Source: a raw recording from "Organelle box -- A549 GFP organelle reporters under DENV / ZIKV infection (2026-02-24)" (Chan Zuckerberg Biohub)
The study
Live A549 human lung adenocarcinoma cells, each well carrying one GFP-tagged organelle marker, were imaged in 3D every 6 h on a spinning-disk confocal, in two uninfected wells, one dengue-virus well and one Zika-virus well per marker.

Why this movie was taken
It is one of 8 fields of the dengue well (C1) with the MAP4 marker, collected for comparison with uninfected (A1, B1) and Zika (D1) wells. It was not chosen for what it shows. Left: GFP-MAP4, a marker for microtubules, as a maximum projection that may not span the cells' whole depth, shown with gamma 0.7 and fixed contrast; the brightest parts can saturate. Right: label-free phase, one plane, reconstructed from brightfield. Scale 0.352 µm per pixel. There are only 4 frames, at 0, 6, 12 and 18 h after the first; filming began a few hours after virus was added, and the dose is not given. No channel reports which cells are infected. Cells can move, divide or detach unseen between frames. Bleaching, drift and focus are uncorrected. Fields of one well may overlap and are not independent replicates.

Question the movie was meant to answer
Do the microtubule marker, cell shape or cell number change over 18 h in a dengue-exposed well, and does any change differ from that in uninfected wells?

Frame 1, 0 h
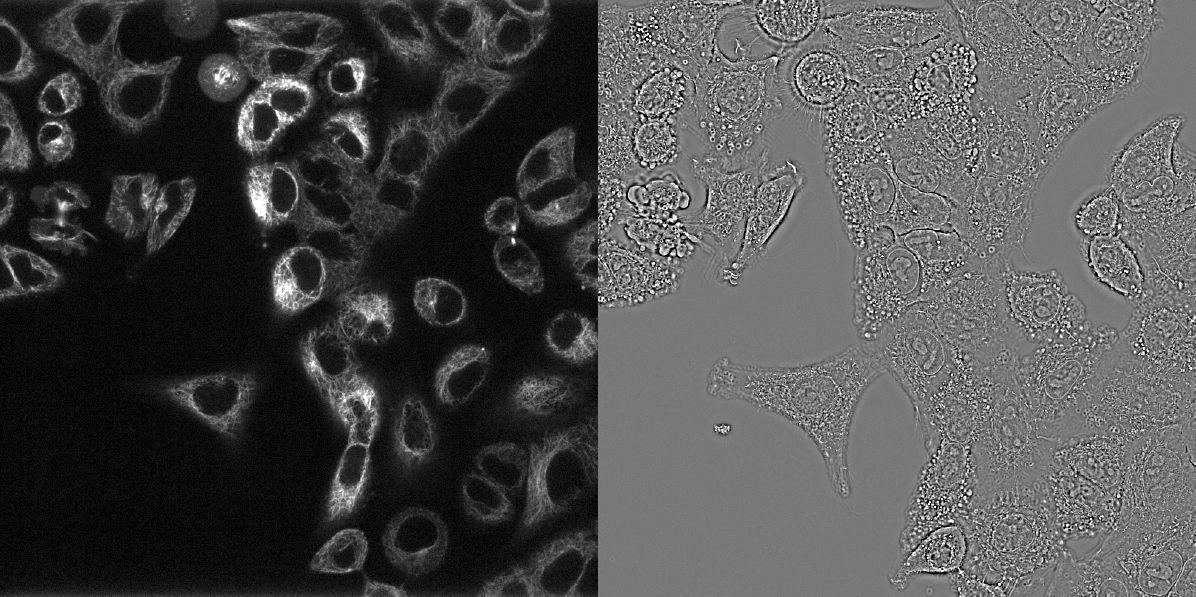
These A549 cells, a lung-epithelial cancer line, depend on microtubules to position organelles, carry cargo and, in mitosis, separate chromosomes. MAP4 binds along the microtubule lattice and helps stabilise it, so GFP-MAP4 reports both the polymer and how much marker each cell carries. From other work, dengue replicates on remodelled ER membranes, often near the nucleus, and in hamster BHK-21 cells its newly made envelope protein associates with microtubules and dynein (PMC3186794). The experiment asks whether the array, cell shape or cell number changes over 18 h.

Most cells are in interphase, with fine filaments wrapping a dark nucleus that excludes MAP4. Several concentrate the marker on one side of the nucleus, probably around the organising centre, although cell thickness could add to this. Brightness varies widely between neighbours, so it cannot identify infection.

The population is cycling. A rounded cell near the top holds a bright, spindle-like structure in diffuse cytosolic signal, beside a second rounded cell cut by the field edge. At the right, two small cells meet at paired MAP4 foci about 5 µm apart with a dark gap between them, as antiparallel bundles lie on either side of a midbody. Toward the left edge, two blebbing lobes are linked by a short MAP4 bar between two dark, nucleus-like regions. This is probably one cell late in division, when polar blebbing is normal (PMC8065111), though its disordered array leaves dying possible. The cells form patches beside bare substrate, where one cell spreads long processes, one of them touching the central patch. This early, none of this can be attributed to dengue.

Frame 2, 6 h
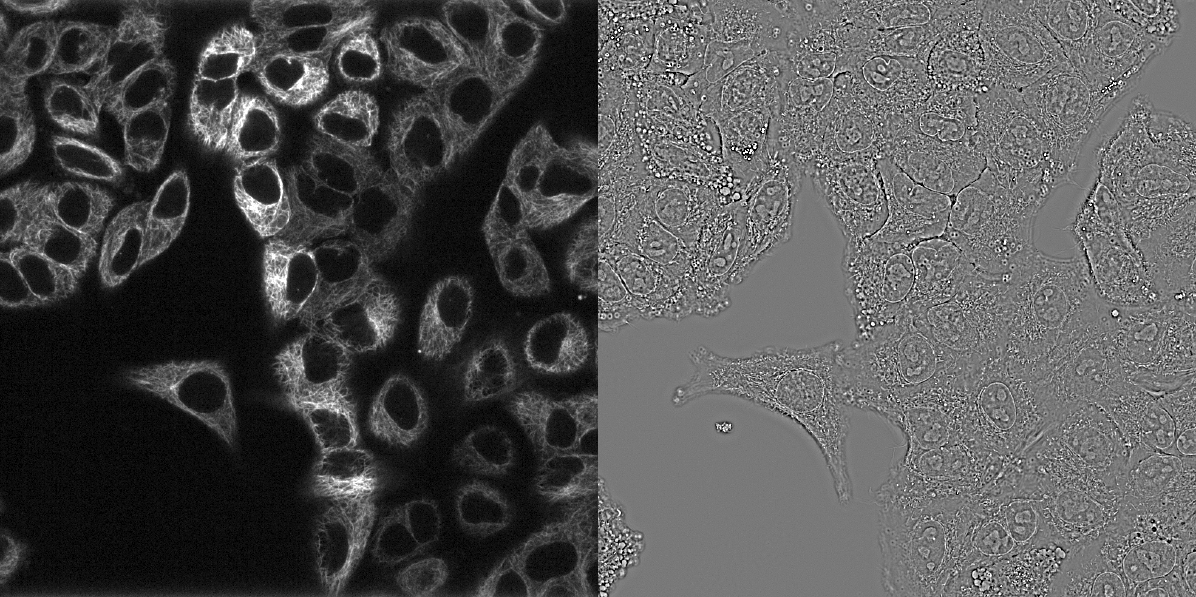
The population is finishing divisions and spreading, with no sign of microtubule collapse. The two daughters at the right that shared a probable midbody are now flat interphase cells without the paired foci, so abscission has probably completed and their tubulin has been reused in interphase arrays. The rounded spindle-bearing cell near the top is gone and flat cells fill that area, consistent with mitotic exit, though six unseen hours prevent tracing its daughters. The small, rounded pair at the upper left has probably flattened too.

Where the blebbing pair was, flat cells with orderly filaments and smooth nuclei lie side by side, as expected if the two lobes were daughters that respread, though detachment and replacement remain possible.

The cells cover more ground: bare substrate falls from about 28% to 20% of the field. The left patch is fuller and has advanced, the gap before the right patch is closing, and another patch has entered at the lower left edge. The cell on open ground keeps its processes, with MAP4 filaments reaching into two of them. Division, spreading and migration, including from outside the field, could all contribute. Ordinary growth is enough to explain these changes.

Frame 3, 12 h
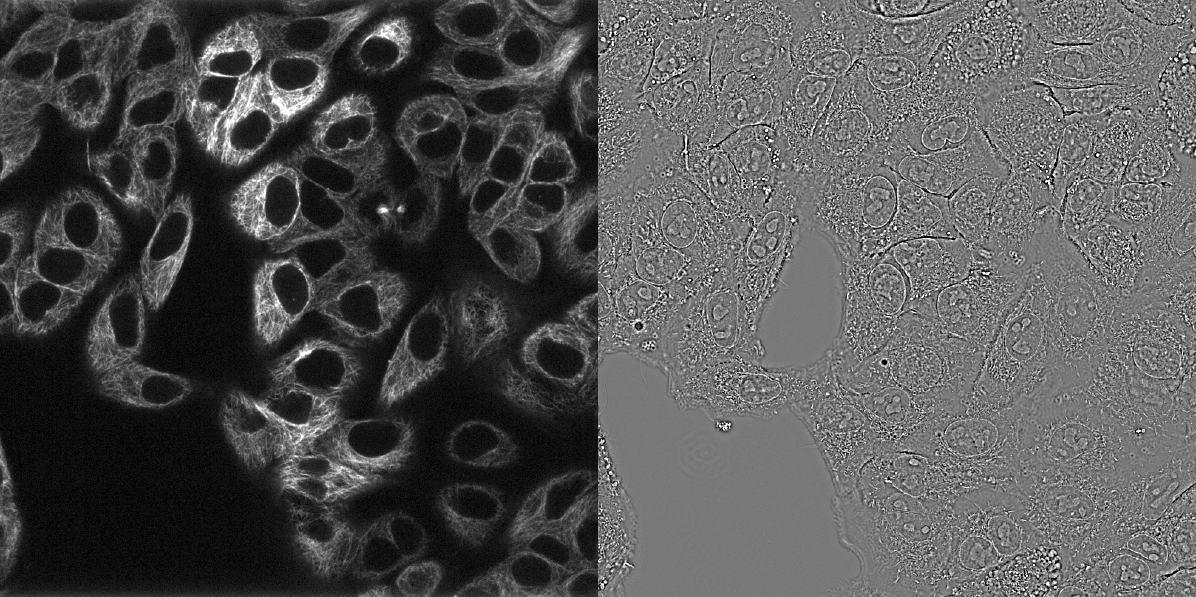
The cells are closing the bare spaces and joining their patches, and bare substrate falls from about 20% to 13% of the field. Phase shows the left patch and central strip now bridged, enclosing a small bare pocket, and the inlet between the central and right patches has filled. The bridge includes a cell whose nucleus lies about 15 µm from where the open-ground cell's nucleus was, so that spread cell has probably become part of the bridge, though six unseen hours leave its identity uncertain. Crawling, spreading and division could all contribute to closure. Border cells keep dense filament arrays, some aligned with their long axis, which could support polarised transport during movement.

Division continues. Two bright MAP4 foci in the upper centre, about 6 µm apart with a dark gap between them, lie between two flat neighbours with re-formed nuclei. No rounded cell is there in phase, so they fit antiparallel microtubule bundles flanking a midbody better than spindle poles. The right patch now holds a compact cluster of small cells, perhaps including recent daughters.

No widespread microtubule collapse or cell loss is evident, although one field without an infection marker cannot exclude subtler dengue effects.

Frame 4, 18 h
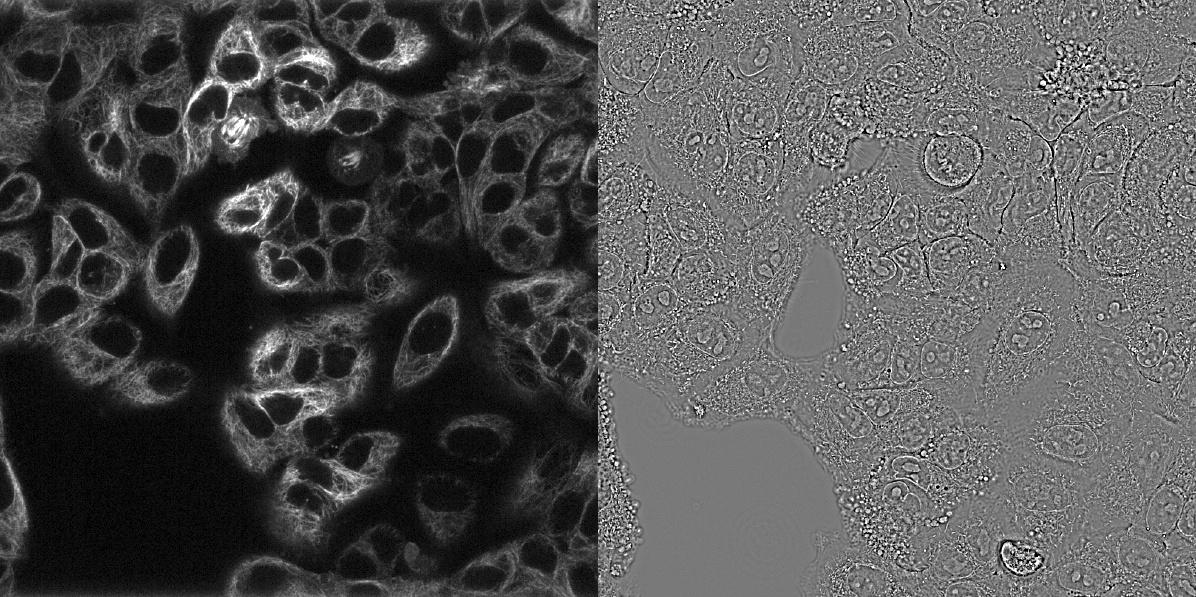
The cells are still cycling, and two have converted their interphase arrays into spindles. In the upper centre one rounded cell, about 20 µm across, holds a compact MAP4 spindle in diffuse signal. Its brighter neighbour carries thick parallel bundles between two blebbing lobes. This fits a cell separating its chromosomes or starting cytokinesis, when blebs at the poles are normal (PMC8065111), but abnormal division remains possible because no marker shows the chromosomes. A small bare gap beside it probably opened as cells rounded and retracted. The two midbody foci are gone, consistent with completed abscission, and small, closely packed cells nearby may include recent daughters.

Closure has slowed: bare substrate falls only from about 13% to 10% of the field. The enclosed pocket shrinks from about 840 to 510 µm², and the large space from about 4,900 to 4,000 µm². A few cells have indented or apparently divided nuclei outlined by MAP4; indented nuclei were already present in earlier frames.

A compact, refractile body at the lower right, about 16 by 12 µm, holds smooth MAP4 signal without filaments or a spindle, so it is more likely a dying cell or fragment than a mitotic cell. A coarsely granular patch at the upper right may be dying or blebbing. Most interphase arrays persist, so any dengue effect on microtubules here is not widespread.

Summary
These A549 cells rebuild one microtubule system for different tasks: interphase arrays that organise and transport their contents, spindles that separate chromosomes, and midbody bundles in the last bridge between daughters. GFP-MAP4 follows these conversions. At 0 h one rounded cell held a spindle-like structure, a pair at the right shared paired midbody-like foci, and a blebbing pair toward the left edge was probably late in division. By 6 h flat interphase cells occupied all three places, consistent with completed divisions, though replacement is possible. By 12 h the left patch had joined the central strip, probably taking in the cell that had spread on open ground, and paired MAP4 foci marked another probable midbody. At 18 h one cell held a compact spindle, and its brighter, blebbing neighbour carried thick parallel bundles that fit late division. Bare substrate fell from about 28% of the field to 20, 13 and 10%, so closure slowed. A refractile body is probably dying and a granular patch may be. Filamentous interphase arrays persisted in most cells throughout.

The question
Partly. In this field the cells kept filamentous MAP4 arrays, changing them locally with division, and changed shape as they spread, packed together or rounded. Cell number rose: one approximate hand count of nuclei and rounded cells gave about 55 at 0 h and 76 at 18 h, and migration into the field could contribute. Compared with four fields from the two uninfected wells, nothing stands out. Bare substrate fell there too (44 to 24%, 46 to 10%, 40 to 12% and 29 to 0%), and in a second dengue field (27 to 4%). Average MAP4 signal over cell-covered ground rose 17% here and about a third in the other dengue field, inside the uninfected range of about 5 to 50%; focus and the fixed projection affect this value. Uninfected cells also keep filamentous arrays and show spindles, midbodies, blebbing pairs and refractile or granular cells. So no gross difference was found, but a subtle or minority effect is not excluded: fields of a well are not independent, starting density differs, control cells were not counted, and no marker or dose shows how many cells here were infected.

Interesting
1. Several cells have indented, lobed or apparently multiple nuclei, with MAP4 filaments in some clefts, most clearly at 12 and 18 h. Strongly lobed nuclei with MAP4 in their clefts also occur in an uninfected well, so infection is not needed to produce them. Microtubules may press on the nucleus, as they do in lamin-deficient heart cells (PMC12611788), or division may have failed. The shapes are fairly clear, the cause unknown. A DNA and lamin stain with viral-antigen staining, compared with controls and after brief nocodazole, would test this.

2. The blebbing pair at 0 h and the blebbing cell with parallel bundles at 18 h probably show vigorous blebbing late in division. Both forms appear in an uninfected field at 18 h, one in a dimmer cell, so neither dengue nor very high MAP4 seems required; abnormal division or death remains possible. Imaging every few minutes with a chromosome marker, in parental and GFP-MAP4 cells, would separate these.

3. Some cells in phase are packed with refractile granules, from 0 h onward and in uninfected fields too. They may be lipid droplets or vacuoles, but focus affects their visibility. Dengue is reported to consume lipid droplets through lipophagy after an early rise (PMC7662613), so an infected cell need not hold more of them. BODIPY, a lysosome dye and viral-antigen staining would tell.

